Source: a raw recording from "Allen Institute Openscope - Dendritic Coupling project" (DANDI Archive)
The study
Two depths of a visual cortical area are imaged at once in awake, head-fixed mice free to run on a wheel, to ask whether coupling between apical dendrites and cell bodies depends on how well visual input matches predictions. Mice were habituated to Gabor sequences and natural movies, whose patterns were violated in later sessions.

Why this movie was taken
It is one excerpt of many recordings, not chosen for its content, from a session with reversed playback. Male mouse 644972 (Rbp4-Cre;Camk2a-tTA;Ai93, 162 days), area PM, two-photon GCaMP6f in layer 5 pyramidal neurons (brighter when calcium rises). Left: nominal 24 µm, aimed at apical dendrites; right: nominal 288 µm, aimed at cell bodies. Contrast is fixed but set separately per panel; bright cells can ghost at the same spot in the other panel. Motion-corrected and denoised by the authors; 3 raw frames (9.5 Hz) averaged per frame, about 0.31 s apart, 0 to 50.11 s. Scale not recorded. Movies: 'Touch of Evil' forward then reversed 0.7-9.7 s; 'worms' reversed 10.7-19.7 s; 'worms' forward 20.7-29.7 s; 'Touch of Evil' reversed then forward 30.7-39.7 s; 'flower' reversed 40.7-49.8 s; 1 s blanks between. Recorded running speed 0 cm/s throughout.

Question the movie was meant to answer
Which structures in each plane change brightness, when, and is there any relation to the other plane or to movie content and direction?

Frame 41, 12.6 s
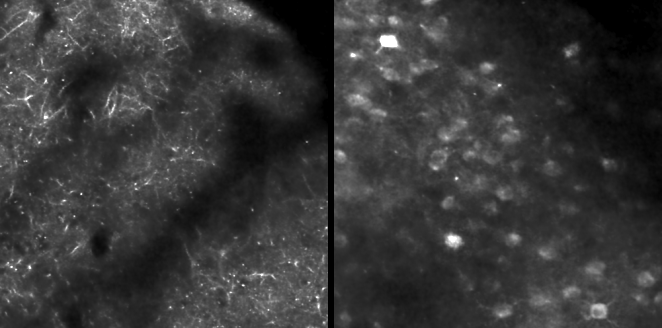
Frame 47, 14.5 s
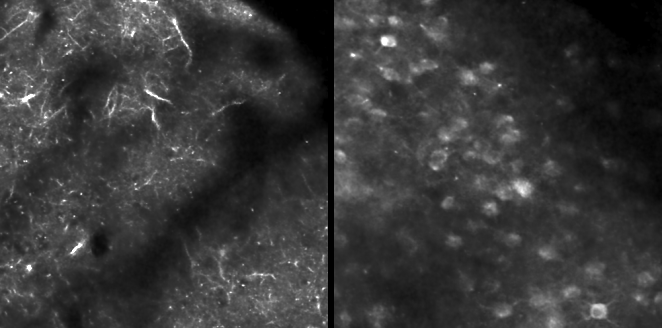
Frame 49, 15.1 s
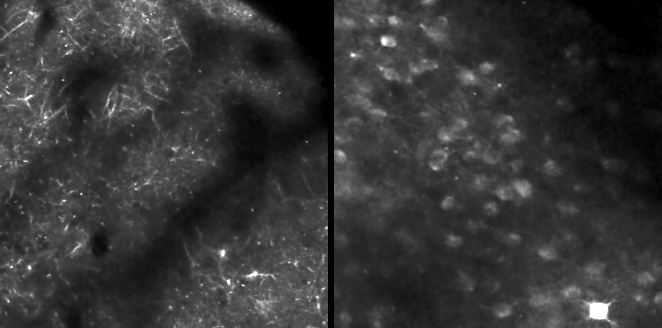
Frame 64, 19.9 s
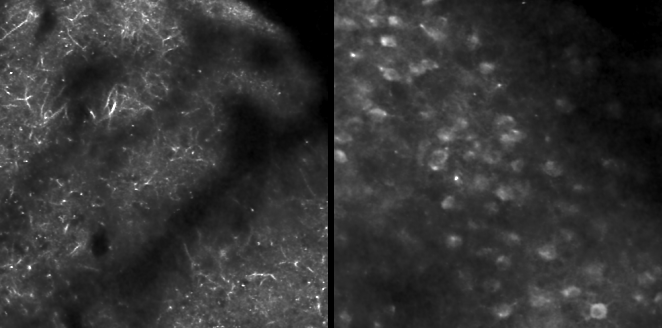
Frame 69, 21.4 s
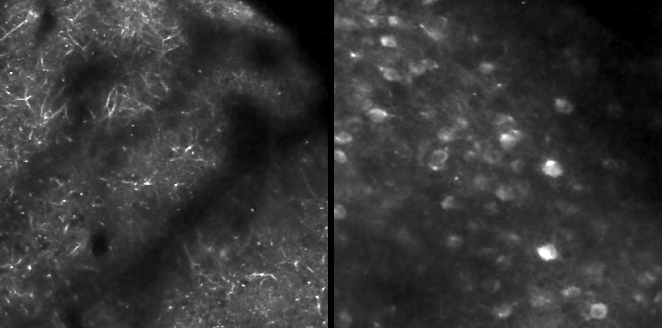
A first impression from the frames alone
One layer 5 soma saturates at nearly mirror-image moments of the reversed and forward 'worms' clips, as if tuned to one image regardless of direction. The frames show the same soma and process saturating at 12.6 s and 28.4 s, and at no other sampled time. The reversed clip runs 10.7-19.7 s and the forward clip 20.7-29.7 s. If one is the exact frame reversal of the other, a response to one image with latency L should give two times that sum to 40.4 s + 2L. Here 12.6 + 28.4 = 41.0 s, so L is about 0.3 s. Onsets one sample earlier would give a shorter latency. This is an ordinary visual delay at this sampling. The notes left both bursts as 'later images or spontaneous firing' and did not test the mirror relation. A direction-tolerant, image-locked response is inferred from one pair of events and could be chance, because many cells and events were searched.

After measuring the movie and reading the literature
One neuron's mirror-timed bursts may be chance
One deep-layer visual neuron flared once during a backward film clip and once at nearly the mirror-image moment of the forward clip, but a single pair like this arises by luck at least one time in ten, and too few repeats are available to tell.

First, what is missing. The claim needs repeated showings of 'worms' in both directions and proof that one is the frame reversal of the other. This excerpt has one showing each, and the record does not confirm exact reversal. The main test cannot be run, and its natural control, three identical clips a week earlier, gave repeatable population timing in only 1 of 3 pairs.

What is seen: one layer 5 neuron in area PM, of 89 measured cell-like regions, fires one large burst early in the backward clip and one late in the forward clip. The soma jumps from 137 to 233 at frame 41 and from 120 to 210 at frame 91, then decays over one to two seconds, with its process lit and its surround nearly flat. Onsets sum to about 41.0 s, give or take 0.3 s, a plausible delay of 0.15-0.45 s. The neuron also has smaller events, one starting on a blank screen at 30.3 s. Denoising, averaging and display saturation cannot make two such bursts; excerpting and after-the-fact choice can make one pair look special.

Is the match luck? One random burst per clip matches in one cell of ten. Among 20 cells rising in both clips, 2 matched and 1.7 were expected (P = 0.52). Without this neuron, the other cells show no mirror pattern (similarity 0.008, p = 0.35), in a test that found two artificial mirror cells in 11 of 12 runs but one in 0 of 12. It therefore cannot judge a lone cell. In the same field a week earlier, the candidate same soma had no burst at the predicted moment in 0 of 3 repeats, but its identity is uncertain.

Against luck: this neuron ranks first of 89 for bursts in both clips, so if size alone picked it, chance is 0.10. A stricter onset rule gave 2 matches in 5 cells, P = 0.04-0.12, though the second is loose. With the neuron included, flipped similarity exceeds all 75 circular shifts, with identity-shuffle p = 0.07.

The nearest paper opened is PMC10619982: responses to scrambled film frames in mouse visual areas, including AM-PM, can be reordered to match the intact film. A true effect would extend that to reversal in a labelled layer 5 cell. No paper on this dandiset was found.

Verdict: observation confirmed for 1 cell and 1 pair. Coincidence is favoured (about 70%); image-locking of this one cell stays open (about 25%); the cause is untested.

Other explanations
A. Image-locked response of this one cell, tolerant of playback direction (about 25%). For: points a-c; brief image-locked fields are common in mouse visual areas. Against: one pair only, blank-time event, 0 of 3 in the uncertain candidate cell a week earlier. That last point is weak, because gain drifts over weeks and the candidate lies about 8 px from the registered position with a different shape.
B. Responses to two different images or motions, one per clip (a few per cent). Not separable with one showing each.
C. Imaging artefact: motion, crosstalk, splice (<2%). Against: localised fast-rise slow-decay signal, process visible, no identical successive frames. A faint rise at the same spot in the shallow panel fits crosstalk.
D. Arousal or a general activity rise. Running is 0 and the ring changes little; pupil data were not available, so not fully tested.
E. A shared tuft event. Different shallow dendrites were bright at the two times, but this soma's tuft is not identified, so untested.

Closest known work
Nearest, PMC10619982 (opened at passages): movie-fields in mouse visual areas including AM-PM; many visual responses to scrambled frames can be rearranged to resemble those to the continuous movie, with mean AM-PM latency 91 ms. Same: image-locked firing tolerant of frame order. Differs: spikes, many repeats, scrambled rather than reversed frames. Left as new, if true: reversal rather than scrambling, and a genetically labelled layer 5 cell in PM.
PMC8397750 (opened at passages): V1 layer 2/3 sparse movie episodes, stable in time, variable in gain over weeks; no reversed clips in the passages returned.
PMC10860604 (opened at passages) and PMC10192216 (opened at passages): similar mice, flow squares reversing direction, not films.
PMC12975128 (opened) and PMC8295255 (opened): no match for reversed or backward films.
PMC6974354 (not opened, abstract only): layer 5 soma-tuft coupling; different question.

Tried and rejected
Whole-trace flipped correlation: slow decay is not mirrored, so r = -0.27 for this cell at L 0.3 s is not evidence against. The positive population value (0.06-0.14) is confounded by activity spanning the 1 s gap between clips.
Mirror-axis scan: no peak at 20.0-21.0 s (-0.01 to -0.03); higher values occur elsewhere.
Circular-shift p = 0.00: not relied on, because one cell carries it and shifts are autocorrelated; still listed as against coincidence.
Natural positive control failed: of 3 pairs of identical forward 'worms', same-order similarity was 0.136 (p 0.00), -0.015 (p 0.81) and 0.012 (p 0.20); the first version of this report misquoted the last two. Pairs of different films gave 0.104 (p 0.01) and 0.233 (p 0.00), so the measure has false positives.
Composite clips mirrored about their centre: 13 tested, none with p < 0.1; the true turning point is undocumented, so uninformative.

